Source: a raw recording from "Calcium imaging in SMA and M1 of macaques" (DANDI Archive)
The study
The authors use head-mounted one-photon miniscopes and implanted gradient-index lenses to image neurons in deep layers of the supplementary motor area (SMA) or primary motor cortex (M1) of four awake rhesus macaques, at rest or reaching to touchscreen targets for reward. AAVs deliver the calcium indicator GCaMP6f, mainly to projection neurons.

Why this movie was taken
It is one of many recordings collected to compare activity across conditions, cell pairs and sequences. This one is SMA of male macaque U, 4 years old, in a reaching session; reach times are not in the file. Left: raw fluorescence, mostly out-of-focus glow. Right: the same field as dF/F above each pixel's 25th percentile, diffuse background removed, black 0 to white +1.3% (asinh scale); active neurons appear as bright spots, fine speckle is noise, and tissue movement can outline vessels or steady spots. The 150 frames span 0 to 29.77 s, about 0.2 s apart, each averaging 4 raw frames (about 20 per second), with pixels binned 4x4. The excerpt was placed around one randomly chosen event from the authors' table. Motion and bleaching are uncorrected; scale is not recorded; the view may be rotated or mirrored.

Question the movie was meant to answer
Which SMA neurons, if any, change their calcium signal during a reaching session, when, and how are their signals related in time?

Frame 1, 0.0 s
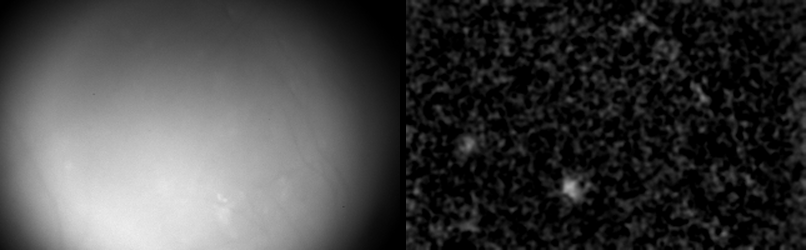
The tissue is the supplementary motor area of an awake macaque, a frontal region that in other work helps prepare and sequence movements. Its deep-layer projection neurons send output to motor cortex, striatum, brainstem and spinal cord. When such a cell fires, voltage-gated channels let calcium in. GCaMP6f binds it and brightens within a few tenths of a second, then fades as pumps and buffers clear the calcium, so each transient is a smoothed trace of a spike or burst. The recording asks which cells do this during a reaching session, and whether they do so together.

At the start most of the field is near its baseline, but two compact, soma-like spots stand above the speckle. The stronger is probably a neuron with raised calcium, and the weaker, some distance away, may be a second. One frame cannot tell whether they are rising, decaying or steadily elevated. The brightest small structures in the raw view lie beside the stronger spot and show no matching dF/F signal, so they are not clearly above their own baseline; strong resting expression or autofluorescence could explain them. Thin dark branching lines are probably blood vessels, whose haemoglobin absorbs light. They will help separate tissue movement from real transients.

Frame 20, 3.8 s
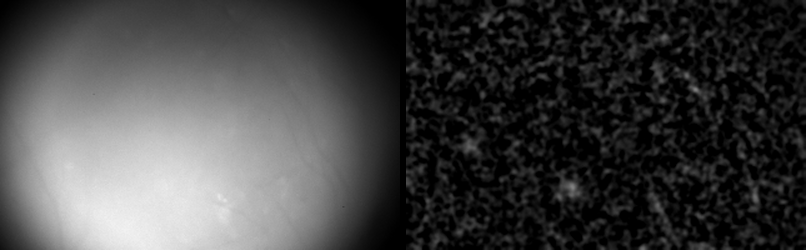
The stronger cell is probably coming down from activity that began before the recording. Its GCaMP6f signal holds for about the first second, then fades gradually, and at 3.8 s it is dimmer but still above the speckle. GCaMP6f usually decays faster than this after a single brief burst, so the neuron may still be firing at a falling rate; slow calcium clearance could also contribute.

The weaker cell is more intermittent. Its signal sinks into the speckle by 2.4 s, then climbs back to about its opening level at 2.6 to 2.8 s, which suggests fresh spikes rather than one long decay.

A third small spot, far from both, appears by 2.0 s, persists at 2.6 s and is nearly gone by 3.4 s. This is probably a brief, weak calcium transient in another neuron. It rises while the stronger cell is declining and about 0.6 s before the weaker cell recovers, so the three do not rise together.

Short streaks come and go along the vessels from the start. The tissue shows no measurable sideways shift, so blood flow is a likelier cause than vessel movement or neuronal firing.

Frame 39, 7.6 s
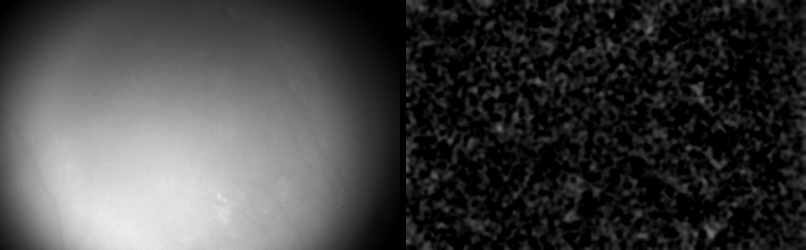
The two cells active at the start both return close to baseline in this interval, leaving the field nearly quiet. The stronger cell fades unevenly: it is still clear at 5.0 s, faint from 5.6 to 7.0 s, and close to the speckle by 7.6 s. A decline lasting several seconds outlasts GCaMP6f's usual decay after one burst, so its firing probably tapered off rather than stopping abruptly. Bleaching or a slow focus shift could also contribute, although the bright raw structures show no matching decline.

The weaker cell again fires intermittently rather than fading smoothly. It is lost in the speckle by 4.8 s, brightens again abruptly at 5.0 s, and is gone by about 6.4 s. The return within a single frame interval points to new spikes. The two signals overlap in time, but their courses differ, which is little sign of shared drive.

Streaks light up at changing places along the main vessels until about 5.2 s, as expected of passing gaps in the blood column. No new neuronal transient is clear.

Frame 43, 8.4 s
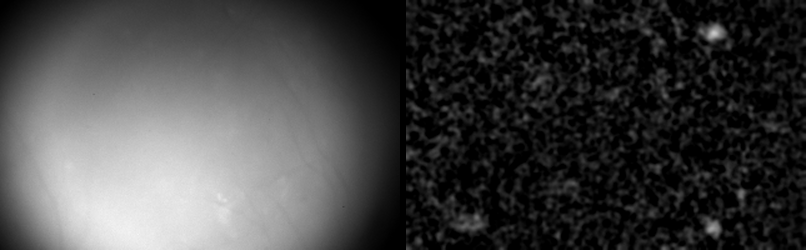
At least two, and probably three, well-separated SMA neurons become active within about half a second, ending the quiet spell. The first, near the lower edge of the field, is at most faint at 7.6 s and clear by 7.8 s. It stays bright through 8.2 s and has perhaps eased slightly by 8.4 s. The second, near the opposite edge, is barely detectable at 7.8 s, obvious at 8.0 s and still brightening at 8.4 s. That climb outlasts GCaMP6f's usual rise after one spike, so this cell is probably firing a burst or sustained train.

A broader, dimmer patch on the far side from both emerges at 8.0 s and persists, perhaps a neuron out of focus or labelled processes.

Tissue movement is an unlikely cause, because the onsets are staggered and neither vessels nor the bright raw structures light up. Shared input, possibly movement-related, could recruit these cells together, but without reach times this is a guess, and calcium onset gives only an approximate firing order.

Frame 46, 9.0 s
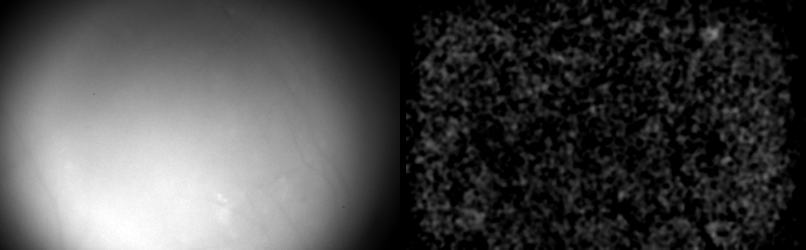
The calcium responses in all three sources are now waning, but at different rates. The cell near the lower edge, which lit up first, dims from 8.4 s and is only a faint patch by 9.0 s, as expected if its burst has ended and pumps and buffers are clearing calcium. The broad patch across the field also weakens by 8.6 to 8.8 s. The cell near the opposite edge eases slightly at 8.6 s but stays bright through 8.8 s, so it probably fired longer, and it weakens further at 9.0 s.

That last step is less certain, because the whole field brightens while the dF/F margins go dark, which could distort the cells' apparent amplitude. The brightening begins modestly at 8.6 s, after the cells light up, and takes a larger step at 9.0 s, by a similar fraction across the field. The tissue does not shift sideways, so in-plane movement is an unlikely cause. Summed activity in out-of-focus cells and neuropil, a blood-volume change, a focus shift or a change in illumination all remain possible, and nothing here separates them.

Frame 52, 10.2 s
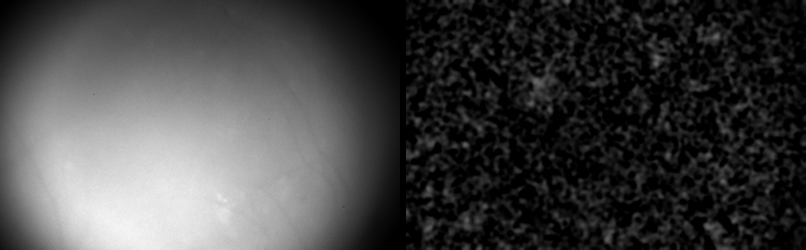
The earlier responders continue to lose calcium while another source strengthens. The cell near the upper edge remains visible to 9.4 s, then sinks close to the speckle and leaves only a faint trace at 10.2 s, consistent with its firing having slowed and calcium being cleared. The lower-edge cell lingers at a low level through 10.2 s, with no convincing second burst.

A compact signal stands out at 10.0 s in the upper central field, away from both, and is broader but still present at 10.2 s. It follows a weak, gradual rise at the same place over the preceding two seconds, so it may be an out-of-focus cell whose activity has been building, and its onset cannot be placed cleanly after the earlier cells.

The field-wide brightening holds until 9.6 s, then falls, with about a third remaining at 10.2 s when the dF/F margins have recovered. This rise and slower fall would suit summed GCaMP6f signal from out-of-focus cells and neuropil, although a blood-volume change could look similar. A patch at the lower edge, below the bright raw structures, appears only at 9.4 to 9.8 s during this brightening, so it may belong to it rather than to one neuron.

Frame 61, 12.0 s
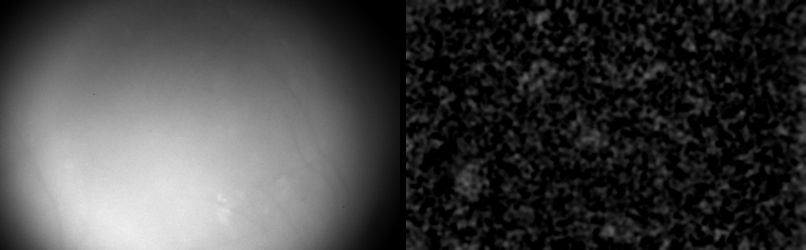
The SMA cells in view are mostly quiet, with weak activity scattered among separate sources and no burst as strong as the one near 8 s. The upper central source stays faint and diffuse through 12.0 s, fluctuating without a clear peak. This supports a real source over noise, but it looks more like an out-of-focus cell or low-rate firing than the start of a strong transient.

A spot near the lower edge, close to the bright raw structures, flickers at 10.4 s, strengthens at 11.6 s and is weaker by 12.0 s, probably a brief calcium transient. A small source near the upper edge becomes visible at 11.2 s and lingers weakly to 12.0 s. At the field's lower edge, on the side opposite the main vessels, another spot shows only at 11.4 to 11.6 s.

At 12.0 s, a broader patch is clear in the lower field, opposite the main vessels, over a faint raw spot, after building from about 11.8 s. The tissue has not shifted sideways, so a neuron becoming weakly active, perhaps out of focus, is the likelier reading, though a focus change is not excluded.

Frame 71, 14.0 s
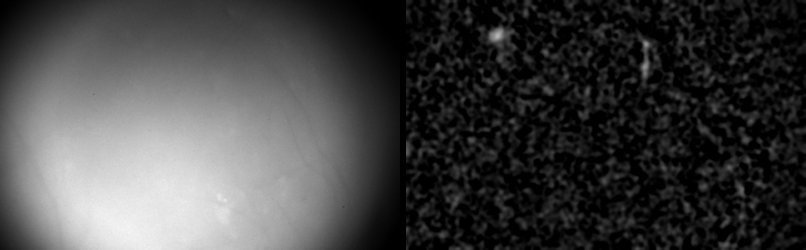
A neuron near the upper edge becomes active at the end of an otherwise quiet interval. Its compact signal is barely there at 13.6 s, clear at 13.8 s and strongest at 14.0 s, a rise fast enough for GCaMP6f reporting a spike burst. It lies away from the faint upper-edge source seen at 12.0 s, and the tissue does not shift, so a transient is likely. Whether firing continues will show in how long it lasts.

A signal on a fine dark vessel line appears as a spot at 13.8 s and a thin streak at 14.0 s, faintly foreshadowed from 13.4 s. Its place and shape suggest blood flow in a small vessel rather than a soma, so I would not call it a co-active cell.

The broad patch from 12.0 s fades, then two signals stand out there at 13.4 s and are gone by 14.0 s. The upper one sits at the weaker cell seen at the start of the recording, so that neuron has probably fired briefly again. The lower one spreads obliquely beside the faint raw spot and remains ambiguous. The upper central source flickers once at 12.6 s, then subsides.

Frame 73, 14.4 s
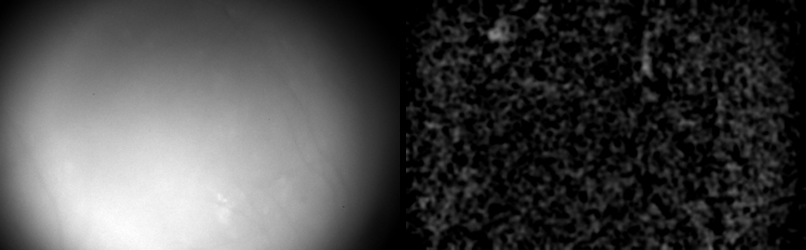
The neuron near the upper edge is already past its peak. Its signal falls from 14.0 to 14.2 s and is a dimmer, more diffuse patch at 14.4 s, consistent with a short burst followed by calcium clearance. It remains above the speckle, so this still looks like a real transient, but no other soma-like source clearly joins it.

The whole field brightens again at 14.4 s and the dF/F margins darken, much as at 9.0 s, after a small rise from 13.6 s. The tissue again shows no measurable sideways shift, so in-plane movement is unlikely; summed out-of-focus activity, a blood-volume change, a focus shift or illumination could produce it. The spread of the fading cell's signal may partly reflect this.

The thin streak persists and reaches further toward the upper edge, and an oblique streak shows on a vessel near the bright raw structures at 14.2 s. With the vessels holding their positions, changing blood flow is the likeliest cause of both, though a labelled neuronal process cannot be excluded for the first.

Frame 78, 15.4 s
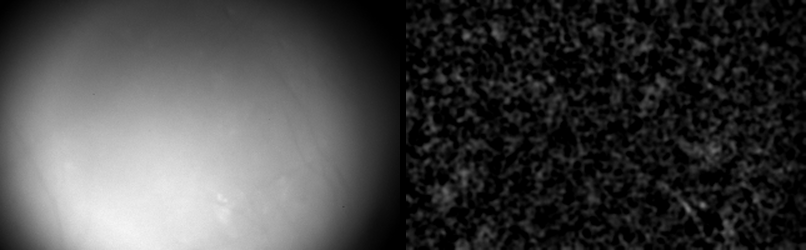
The neuron near the upper edge continues to clear calcium, with no sign of a second burst. Its signal falls to about half its peak by 14.6 to 15.0 s and leaves a weak, flickering patch near the speckle by 15.4 s. That fits a short burst followed by calcium clearance, without the multi-second declines seen at the start of the movie. No other compact source holds a clear signal, so this event looks isolated among the resolved cells. A soft haze beside the main vessels at 15.4 s is too diffuse to call a neuron.

The thin streak breaks up: signal reappears lower along the same line at 14.8 and 15.0 s, then fades. Changing signal along a fixed line fits a vessel better than a neuron. A new oblique streak near the bright raw structures at 15.4 s lies on a vessel branch and probably also reflects flow, since the tissue does not shift.

The field-wide brightening again subsides, this time to less than half within about a second, faster than after 9.0 s. Summed out-of-focus GCaMP6f signal or a blood-volume change could both give this time course.

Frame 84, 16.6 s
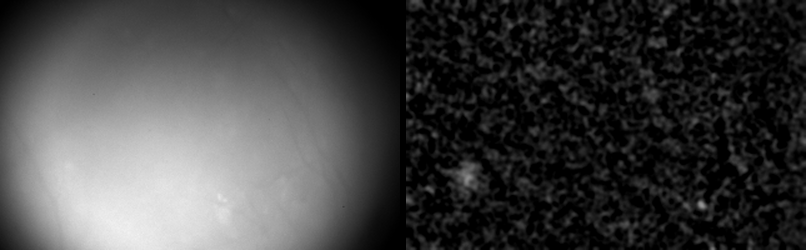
A neuron becomes active in the lower field, on the side opposite the main vessels. Its signal is indistinct at 16.2 s, clear at 16.4 s and stronger and more compact at 16.6 s, a rise fast enough for GCaMP6f reporting a spike burst. Its soft margin suggests a source slightly out of focus. It lies where the broad patch appeared at 12.0 s, so that patch was probably weaker activity of the same cell, and the tissue does not shift as it brightens.

A second compact spot, beside the oblique vessel streak, is also probably a neuron. It was already present at 15.4 s, was lost at 15.6 to 15.8 s, then rose by 16.2 s and holds to 16.6 s while the streak comes and goes. Its fixed, rounded shape favours a soma, although the vessel is close enough to leave some doubt. The two signals begin within about 0.2 s of each other, which is weak evidence for co-activation.

The lower-edge source near the bright raw structures, last active at 11.6 s, brightens again at 16.2 s and is already fading at 16.4 s, probably a very brief transient.

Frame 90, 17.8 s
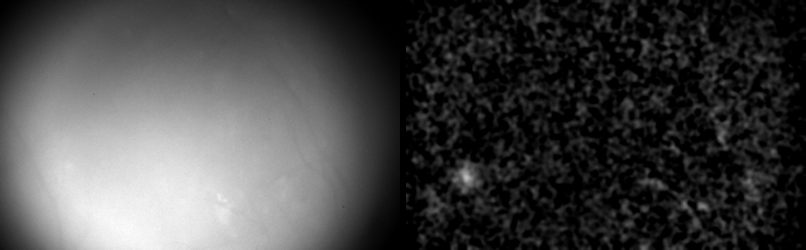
The neuron in the lower field, opposite the main vessels, fires through a clear calcium transient. Its GCaMP6f signal climbs to a peak at about 17.0 to 17.2 s, roughly 0.6 s after it became clear, then declines slowly and is still well above the speckle at 17.8 s. This rise and slower fall, with nearby vessels unlit, favours firing over tissue movement. The compact core points to one soma rather than a group of processes, and the halo is probably scattered light or labelled dendrites. The climb suggests a burst or short train of spikes.

The spot beside the oblique vessel streak keeps its place and holds a weak, nearly level signal through 17.8 s, even as the streak fades and returns at 17.6 s. That steadiness supports a second neuron firing at a low rate alongside the first, without a matching peak.

At 17.8 s the raw field brightens and a dF/F margin darkens, as at 9.0 and 14.4 s. Diffuse patches near the main vessels at 17.6 and 17.8 s change place between frames while the vessels themselves stay put, so blood flow is likelier than new neurons.

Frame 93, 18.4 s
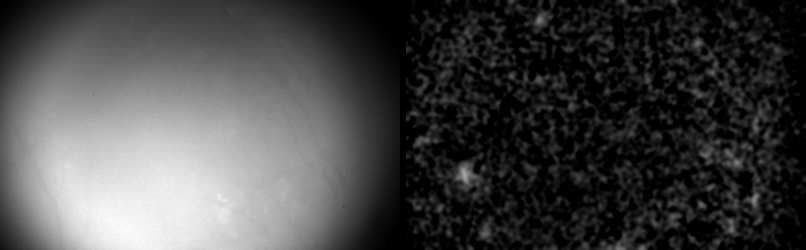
The lower-field neuron still carries elevated calcium about 1.3 s after its peak. Its GCaMP6f signal eases only slightly and keeps a compact core through 18.4 s. Such a slow fall suggests continued firing at a reduced rate, though slow calcium clearance could also contribute.

A small source near the upper edge appears at 18.0 s, dims at 18.2 s and is visible again at 18.4 s in the same place, where a weak signal was seen at 11.2 to 12.0 s. It is probably a weak transient in another neuron, overlapping the first cell's decay rather than its onset. The spot beside the oblique vessel, meanwhile, fades after 18.0 s. A faint patch at the lower edge, below the bright raw structures, is emerging at 18.4 s.

The bright signal near the main vessels looks vascular: it is a patch at 17.8 s, a streak further along at 18.0 s and a compact spot beyond that at 18.2 s, with perhaps a trace further on at 18.4 s. This progression suggests a gap between red cells, or another passing element, carried by flow.

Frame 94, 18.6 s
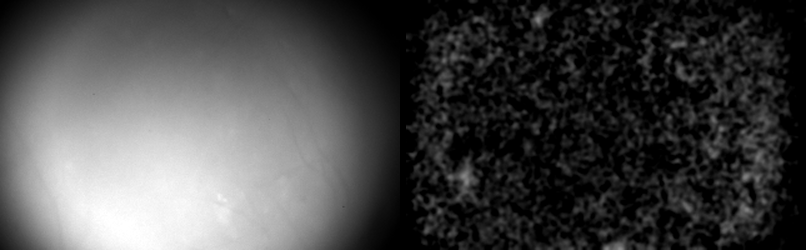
The lower-field neuron loses more of its calcium signal, about 1.5 s after its peak. Its compact core dims to a softer patch by 18.6 s, as expected if firing has slowed and calcium is being cleared. The step is larger than those just before it, but the whole raw field brightens further in the same frame and the dF/F margins darken, so part of the apparent loss may not be a real fall in calcium.

The small source near the upper edge holds its place and brightness, which strengthens the case for a weak transient in another neuron. The patch at the lower edge, near the bright raw structures, strengthens. It could be an out-of-focus cell, but the same place lit up during the brightening near 9.4 s, so it may be part of the field-wide change.

The haze beside the main vessels is broad and has no stable soma-like core. It accompanies the field-wide change, so blood volume or diffuse activity could explain it; the tissue itself does not shift. The trace further along the vessel at 18.4 s does not clearly continue, leaving the flow interpretation tentative.

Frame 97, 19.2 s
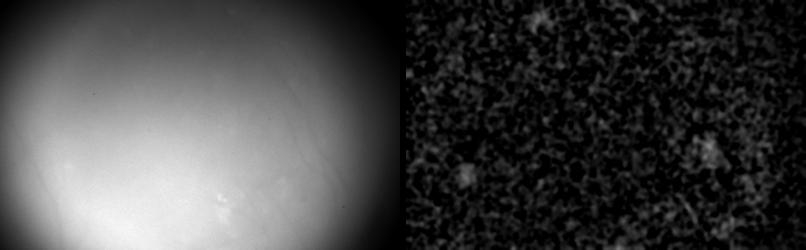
A neuron beside the main vessels is probably becoming active, slightly out of focus. Its soft patch emerges from the haze at 18.8 s, is less distinct at 19.0 s and is clear again at 19.2 s, as the field-wide brightening subsides and the dF/F margins recover. Part of that haze therefore has a fairly stable core. The tissue does not shift, but its uneven rise and changing outline still leave a blood-volume or flow change possible.

The lower-field neuron continues its slow decline. Its signal holds at 18.8 s, then dims to a small patch that is still above the speckle at 19.2 s, about two seconds after its peak, so late spikes or slow calcium clearance probably prolong it. The weak upper-edge source persists but varies in shape, without a clear new rise.

The lower-edge patch peaks and spreads at 18.8 s and is fading by 19.2 s, in step with the field-wide brightening, so it remains tentative as a neuron. A thin oblique streak at 19.2 s is probably vascular.

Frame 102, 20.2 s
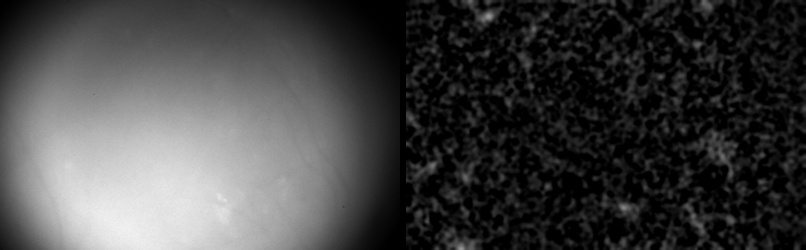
A second lower-field neuron probably becomes active as the first finishes, and further cells begin to join it at the end of the interval. It lies at the field's lower edge, beyond the fading cell and well away from the earlier tentative patch near the bright raw structures. Its signal is faint at 19.4 s, clearer at 19.6 s, strongest at 20.0 s and still present at 20.2 s. The first neuron falls to about a quarter of its peak by 19.8 s and to a trace by 20.2 s, some three seconds after its peak.

At 20.2 s a spot brightens near the upper edge, at the place where a cell fired briefly at 2.0 s, so the same neuron is probably firing again. Weak signals are also emerging at the upper edge toward the main vessels and near the margin opposite those vessels.

The source beside the main vessels holds its place through 20.0 s, strengthening the case for a slightly out-of-focus neuron with sustained weak firing. At 20.2 s it dims and stretches along an oblique line, where vessel flow may add to it.

A weak spot at the bright raw structures emerges at 20.0 s and peaks at 20.2 s. The tissue has not shifted, so a small transient there is possible, but streaks nearby leave flow plausible. The weaker upper-edge source from 18.0 s fades.

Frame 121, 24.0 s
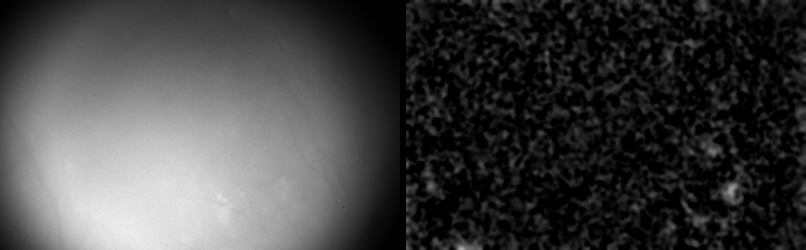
At least four well-separated SMA neurons are active within about a second, the broadest overlap so far. The second lower-field neuron is already bright from 20.0 s. The upper-edge cell that also fired at 2.0 s peaks at 20.4 s. Another at the upper edge toward the main vessels, and one near the margin opposite them, both climb from about 20.2 s to peaks at 20.6 to 20.8 s. Shared input, possibly movement-related, could recruit them together, but a single coincidence is weak evidence and calcium gives only an approximate order.

Their decays differ. The lower-field neuron falls close to the speckle by about 22 s. The upper-edge cell and the margin cell, which looks elongated in one frame but round in others, become weak by 23 s. The upper-edge cell toward the vessels falls smoothly and is still faintly visible near 24 s. Such long tails suggest several spikes each, or slow calcium clearance.

The spot at the bright raw structures is gone by 20.8 s, so it remains unconfirmed as neuronal. The source beside the main vessels fluctuates in place, consistent with weak firing out of focus.

At 24.0 s a compact source appears close to those vessels, probably a neuron beginning a transient. The second lower-field neuron also brightens again from about 23.4 s, suggesting renewed firing.

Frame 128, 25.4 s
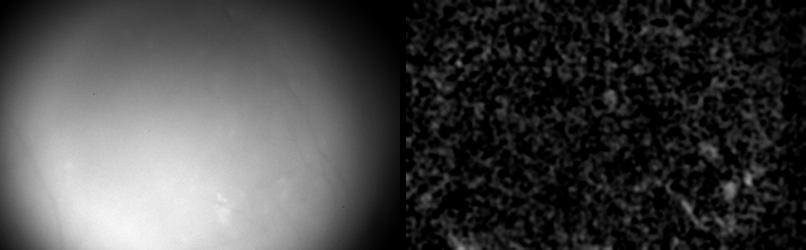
The neuron close to the main vessels peaks and then sustains a raised calcium signal. Its GCaMP6f signal is strongest at 24.2 s and dips by 24.6 s, but it recovers partly at 25.0 s and keeps a compact core, at more than half its peak, through 25.4 s. A partial recovery during the decay suggests further spikes after the first burst. This fixed position favours a neuron over a vascular origin.

The second lower-field neuron dims after 24.2 s but stays well above the speckle throughout, so its firing has eased rather than stopped. At 25.4 s its patch is drawn out along an oblique line, near a thin vessel at that margin. The tissue does not shift, so changing flow in that vessel may add to its shape.

The softer source beside the main vessels disappears around 24.8 to 25.0 s and returns by 25.4 s. At that point several streaks and a small new spot appear along nearby vessels, the raw field brightens modestly and one dF/F margin darkens, making blood flow or volume likely contributors. A compact spot in the upper central field at 25.4 s may be another neuron becoming active, but it needs further frames.

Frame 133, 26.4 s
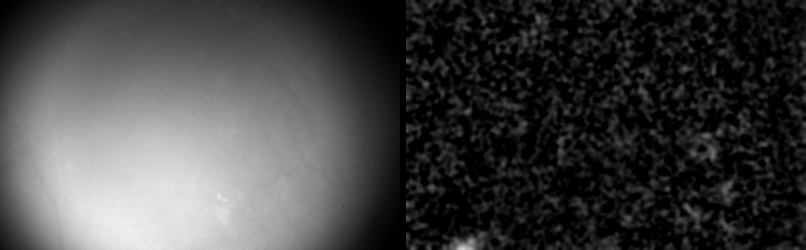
The second lower-field neuron fires more strongly again. Its GCaMP6f signal, which had not returned to baseline, is low at 25.6 s, rises at 25.8 s and climbs to a bright, compact core by 26.0 to 26.4 s. Calcium that builds over several tenths of a second suggests a burst or short train rather than one spike. The cell sits at the field edge where a thin vessel leaves the view, so only part of it is seen, but the signal stays compact instead of running up that vessel and the tissue does not shift, which favours firing.

The compact neuron close to the main vessels fades to near the speckle by 26.2 s, ending an episode of about two seconds. The softer source beside it flickers in roughly the same place, consistent with low-rate firing out of focus, with no new peak. The small spot beside them vanishes by 25.6 s, and the oblique streaks shift and fade, as expected of flow.

A weak spot returns near the upper edge at 25.8 to 26.0 s, at the site active near 18.0 s, probably a small transient. The upper central spot is lost by 25.6 s, too brief to support the transient I suggested. The modest field-wide brightening peaks at 25.6 s and is gone by 26.0 s.

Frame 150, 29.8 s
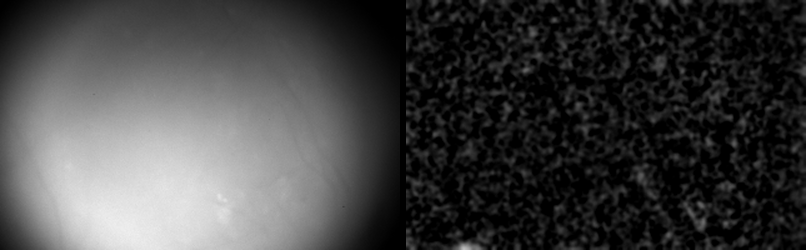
The second lower-field neuron keeps a raised calcium signal to the end of the recording while most of the resolved population stays quiet. Its GCaMP6f signal stays well above the speckle in every frame after 26.4 s, eases to about half its peak by 27.8 s, then climbs to its highest level at 28.8 s. A long tail alone could be slow clearance, as in other cells here, but the second climb points to renewed firing. By 29.8 s the visible patch is smaller and hugs the field edge; the tissue has not shifted, so firing is probably easing.

The weaker cell from the start of the recording brightens again at 28.8 to 29.2 s, in the same place, and fades by about 29.6 s, probably another brief transient. It coincides with the lower-field neuron's new peak, which is only one coincidence.

The closer soft source beside the main vessels lingers weakly to about 28.6 s, then is lost without a new peak. Spots near the upper edge at 27.0 s and by the vessels at 27.6 s do not persist, so they are not convincing transients. The oblique streak returns along one line throughout, as expected of a vessel.

Overall, the cells mix separate events with clusters near 8 and 20.5 s; without reach times, neither can be tied to movement.

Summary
SMA projection neurons turn spike bursts into calcium entry, which GCaMP6f reports as a fast rise and a slower, clearance-limited fall. Here a small set of neurons became active sparsely, with two clusters. Two cells were already elevated at 0 s; the stronger faded by about 7.6 s, while the weaker fired intermittently and reappeared near 13.4 and 29 s. At 7.6 to 8.2 s two cells, and probably a third out of focus, lit up within about half a second, then decayed at different rates. Weaker sources followed, with an isolated transient near the upper edge at 14.0 s. A lower-field neuron peaked near 17.1 s and took about three seconds to fade. At 20.0 to 20.8 s four well-separated cells peaked within about a second, one of them a cell that had also fired at 2.0 s. A cell close to the main vessels peaked at 24.2 s and stayed raised for about two seconds. A neuron at the lower edge, active near 20 s and again from about 23.4 s, rose further from 25.8 s and stayed elevated to the end, with a new peak at 28.8 s. Streaks along vessels probably reflect blood flow, since the tissue shows no measurable sideways shift. Field-wide brightening at 9.0, 14.4 and 17.8 to 18.6 s remains unexplained.

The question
Partly answered. Several SMA neurons change their calcium signal, and their timing is visible. The best examples are the cells at 7.6 to 8.8 s, the upper-edge cell at 13.8 to 14.6 s, the lower-field cell at 16.4 to 19.6 s, the four cells at 20.0 to 21.4 s and the lower-edge cell at 25.8 to 29.8 s. Many are active separately. The clusters near 8 and 20.5 s hint at shared drive, but two coincidences cannot establish it, and 0.2 s sampling of a slow indicator gives only approximate order. Cells that look silent may still fire: in mouse cortex, population imaging with GCaMP6 often detected fewer than 10% of single spikes (PMC8060029). Sources beside vessels, including those at 16.2 to 18.0 and from 18.8 s, remain less certain. Without reach times, no signal can be tied to preparation, movement or reward.

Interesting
1. Neurons differ in how long calcium stays raised. Half-fall takes about one second in the upper-edge cell at 14.0 s, about two in the lower-field cell at 17.1 s, and the lower-edge cell is still raised after four seconds (25.8 to 29.8 s). This could mean brief versus sustained firing, or different calcium buffering and indicator levels. I am moderately sure of the difference, but not its cause; the lower-edge cell's second climb favours repeated firing. Cell-attached recording with imaging would separate these, and comparing many events per cell would show whether duration is a cell property.

2. The whole field brightens by several percent, with a small lead-in before a sharp step, and takes from about one second (14.4 s) to more than two (9.0 s) to subside. It could be summed neuropil activity, blood volume, focus or illumination; sideways movement is excluded. In mouse cortex, haemodynamic change alone altered apparent fluorescence by about 1% at movement onset (PMC12119086). A rest recording from the same animal also shows field-wide changes of similar size, though slower, so they are not specific to reaching. The event is clear, the cause is not. Aligning it to reaches, licking and head acceleration, with a calcium-independent control channel, would test this.

3. The brightest raw structures show no convincing transient; the spot there at 20.0 to 20.2 s was weak and brief. They may be overexpressing, unhealthy cells or autofluorescent material. Confidence is low; longer recordings and histology for nuclear GCaMP or lipofuscin would help.

